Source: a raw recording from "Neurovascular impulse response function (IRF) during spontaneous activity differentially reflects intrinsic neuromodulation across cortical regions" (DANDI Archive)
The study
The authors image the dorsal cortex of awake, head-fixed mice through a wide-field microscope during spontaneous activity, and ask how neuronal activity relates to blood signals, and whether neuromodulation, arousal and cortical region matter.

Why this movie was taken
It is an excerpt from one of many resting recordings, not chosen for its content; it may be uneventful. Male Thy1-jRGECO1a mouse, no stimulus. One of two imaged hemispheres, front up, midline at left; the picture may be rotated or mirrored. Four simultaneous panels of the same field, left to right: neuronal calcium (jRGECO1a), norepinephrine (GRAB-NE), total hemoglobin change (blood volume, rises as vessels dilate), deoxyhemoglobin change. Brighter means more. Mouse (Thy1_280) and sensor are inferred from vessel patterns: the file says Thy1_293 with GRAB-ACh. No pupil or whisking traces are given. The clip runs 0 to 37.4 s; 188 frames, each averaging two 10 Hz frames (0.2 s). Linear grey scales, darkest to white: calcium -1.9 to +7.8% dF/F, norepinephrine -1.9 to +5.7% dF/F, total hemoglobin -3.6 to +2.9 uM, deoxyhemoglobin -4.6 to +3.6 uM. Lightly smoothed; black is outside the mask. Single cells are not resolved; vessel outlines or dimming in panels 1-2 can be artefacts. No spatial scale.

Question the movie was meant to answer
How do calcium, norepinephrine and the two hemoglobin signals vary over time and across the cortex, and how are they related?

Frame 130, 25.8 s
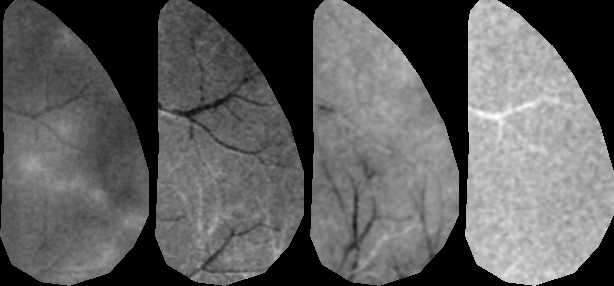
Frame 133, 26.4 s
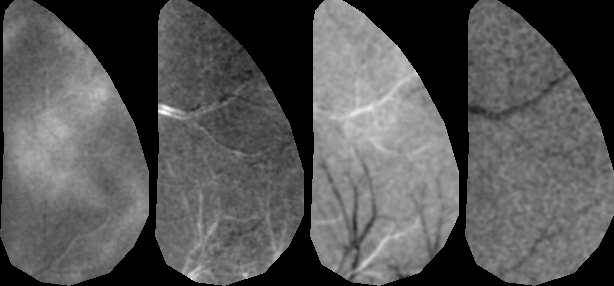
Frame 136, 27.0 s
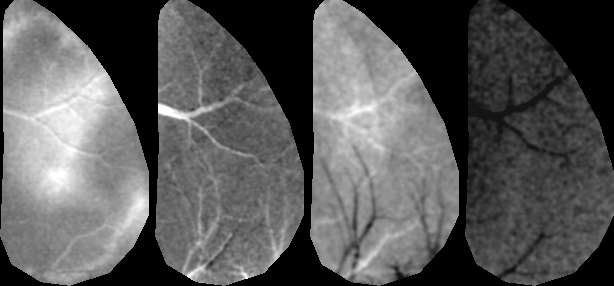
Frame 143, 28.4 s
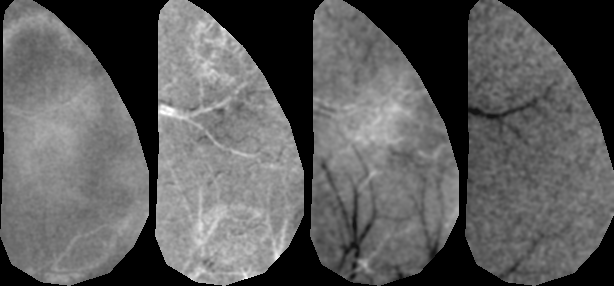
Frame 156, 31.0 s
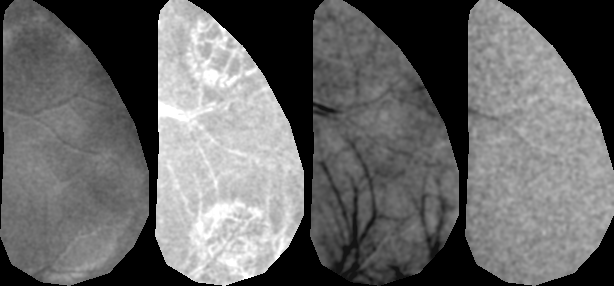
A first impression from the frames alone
Deoxyhemoglobin falls at burst onset, too early and too broadly for local dilation. Seen: before and during the burst at 26-27.6 s deoxyhemoglobin drops to about -3 uM nearly everywhere while hemisphere total hemoglobin hardly changes. The drop is under way as central neurons start to brighten. At 12.2 s it drops without added volume, and at 36.4-36.8 s it drops while volume falls. Established: local functional hyperemia usually takes about 0.5-2 s and raises volume; respiration and arousal can raise arterial oxygen. Inference: a systemic oxygenation step, such as a deep breath at movement onset, may accompany or precede each cortical burst, so part of the blood-oxygen signal would not report local activity. Washout by the preceding refilling, by faster flow at constant volume, or movement also fits.

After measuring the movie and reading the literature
Early deoxyhemoglobin fall follows a brain-wide blood refill
Deoxygenated blood really does drop across the mouse cortex around bursts of activity, but the part that comes before the burst follows a rise in blood volume half a second earlier, and the extra part mostly comes about 0.6 to 2 seconds after the burst begins, as ordinary blood-flow responses do.

First, what cannot be tested: breathing, arterial oxygen and flow were not recorded, so the reader's cause can only be judged by timing.

Around the burst at 26 s, deoxyhemoglobin drops across the whole hemisphere. The reader saw this correctly: the mean goes from +1.3 to -2.8 uM between 25.6 and 27.6 s, every smoothed pixel takes part, and the drop has begun by 26.2 s, a frame before mean calcium rises.

The argument that it is 'too early' rests on blood volume hardly changing, and that holds only because the window opens at 26.0 s. In the preceding 1.4 s total hemoglobin climbs by about 1.5 uM; its half-rise leads the deoxyhemoglobin half-fall by about 0.6 s. At 12.2 s most of the fall also follows an earlier refill, though a smaller step at the burst does not. The 36.4 s example is a one-frame drop of both hemoglobin signals and may be optical.

The order is general: volume rises first in 36 of 43 rapid falls in six clips from four mice, against about 20 of 43 by chance, and only 9 of 43 lie near a large calcium burst. Across 12 burst onsets, deoxyhemoglobin falls by at least 0.7 uM beforehand in 6, but rises in 5; outside this clip it falls in 3 of 9. In the 0.6 s before onset nothing remains below the level predicted from volume (mean +0.13 uM). Thus no early step is needed. That fresh blood displaces deoxygenated blood is inferred, not measured.

Washout is not the whole story. During the bursts deoxyhemoglobin goes lower than volume predicts in 12 of 12, beyond non-burst windows in 9 of 12, and at the 26 s burst this excess is the larger share. It develops after onset: -0.25 uM in the first 0.6 s, then -1.07 and -1.41 uM in the next two bins. That is the usual delay of a blood-flow response, in which flow can exceed measured volume change; the source is inferred. Against this, in two of three bursts in this clip the excess is already over 1 uM within 0.6 s, it is broad, and its spatial tie to calcium is weak. A breath or arousal-linked delivery step accompanying bursts therefore stays open, but unlikely.

Respiration-driven global oxygenation was directly shown in awake mice (PMC6893036), so even that reading would be a new case of a known kind. Verdict: a real fall, a description that missed the refill, and an interpretation not supported. The source paper was not reachable; its record does not mention this.

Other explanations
A. Systemic arterial oxygenation step preceding or accompanying each burst (reader). Needs respiration and arterial oxygen: cannot be run here. For: respiration drives global oxygenation in awake mice (PMC6893036); residual is broad (pixel SD 0.3-0.4 uM, 97-100% of pixels below -0.5 uM); fall of >=0.7 uM before onset in 6 of 12 bursts against 2.9 by chance (p 0.037, one of several tests). Against: mean pre-onset change is not unusual (-0.20 uM, p 0.24), 5 of 12 rise, only 3 of 9 outside this clip fall, and nothing is left before onset after the volume prediction; arterial blood is nearly saturated (established knowledge). About 10% as a main cause of the burst excess; under 5% for the early fall.
B. Optical or correction coupling of calcium and HbR. For: near-zero-lag residual correlation; bright veins in calcium panel during bursts. Against: frame-difference correlations are only -0.23 to +0.10; 34 of 43 falls have no large burst nearby; excess grows after onset. 10% for part of the excess.
C. Movement. For: vein-edge shifts at 12.2-12.8 and 27.4-27.6 s. Against: 26.0-27.0 s is largely free (index up to 2.1); no relation to HbR steps (|r| at most 0.22). Possible for the 12.2 s step and, as an optical shift, 36.4 s.
D. Lower oxygen use. Calcium rises; under 3%.

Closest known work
Nearest: PMC6893036 (opened in passages). Same: global oxygenation rise in awake head-fixed mice, including frontal cortex without vasodilation, persisting when activity and vasodilation are blocked and following respiration. Different: respiration and arterial oxygen measured, aligned to locomotion; here neither is. Left as new here: only the timing detail that the early fall follows a volume refill in spontaneous bursts.
PMC10592480 (opened in passages): Thy1-jRGECO1a mice; HbT and HbO up, HbR down with spontaneous movement; breathing signals at 1-4 Hz, hemodynamics low-passed at 0.25 Hz. The passages I read do not give HbR timing relative to burst onset.
PMC4922613 (opened in passages): global hemodynamic component correlated with pupil; no HbR timing in passages read.
PMC11177117 (opened in passages): method.
PMC12361817 (not opened): flow- and vasomotion in awake mouse by laser speckle.

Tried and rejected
Needed but impossible here: respiration, arterial or tissue oxygen, flow, locomotion, silencing neurons; no behaviour traces for this clip.
Could processing produce it? The panels are hemisphere excerpts, 2-3 frames averaged, smoothed and 8-bit; averaging blurs lags below about 0.2-0.3 s, so one-frame leads of HbR over calcium are not reliable. HbT and HbR come from the same two reflectance channels; +/-30% mixing does not reverse their order but moves the median lag from 0.18 to 0.40 s. Clips 028, 005, 019, 036 and 038 are excerpts of 37-56 s; 028 has frame numbers just before main, yet its end does not join main's start (HbR -0.05 against -2.57 uM), so they may be different runs or baselines.
Against my reading: 7 of 43 falls have HbT later; HbT-only models underpredict HbR, also in a non-burst fall (19.6-20.4 s, residual -0.55); three lag models give different residual sizes (about -1.4, -1.4, -2.1 uM at the 26 s burst), so size is approximate; adding calcium improves held-out prediction in 6 of 6 clips (r 0.72-0.89 to 0.82-0.94); spatial residual-calcium correlation is weak and variable (-0.52 at 26.6-27.8 s, -0.23 at 12.2-14 s), so local origin is not shown. HbT peak frequency differs among clips (0.11-0.48 Hz), so I do not claim one fixed rhythm.

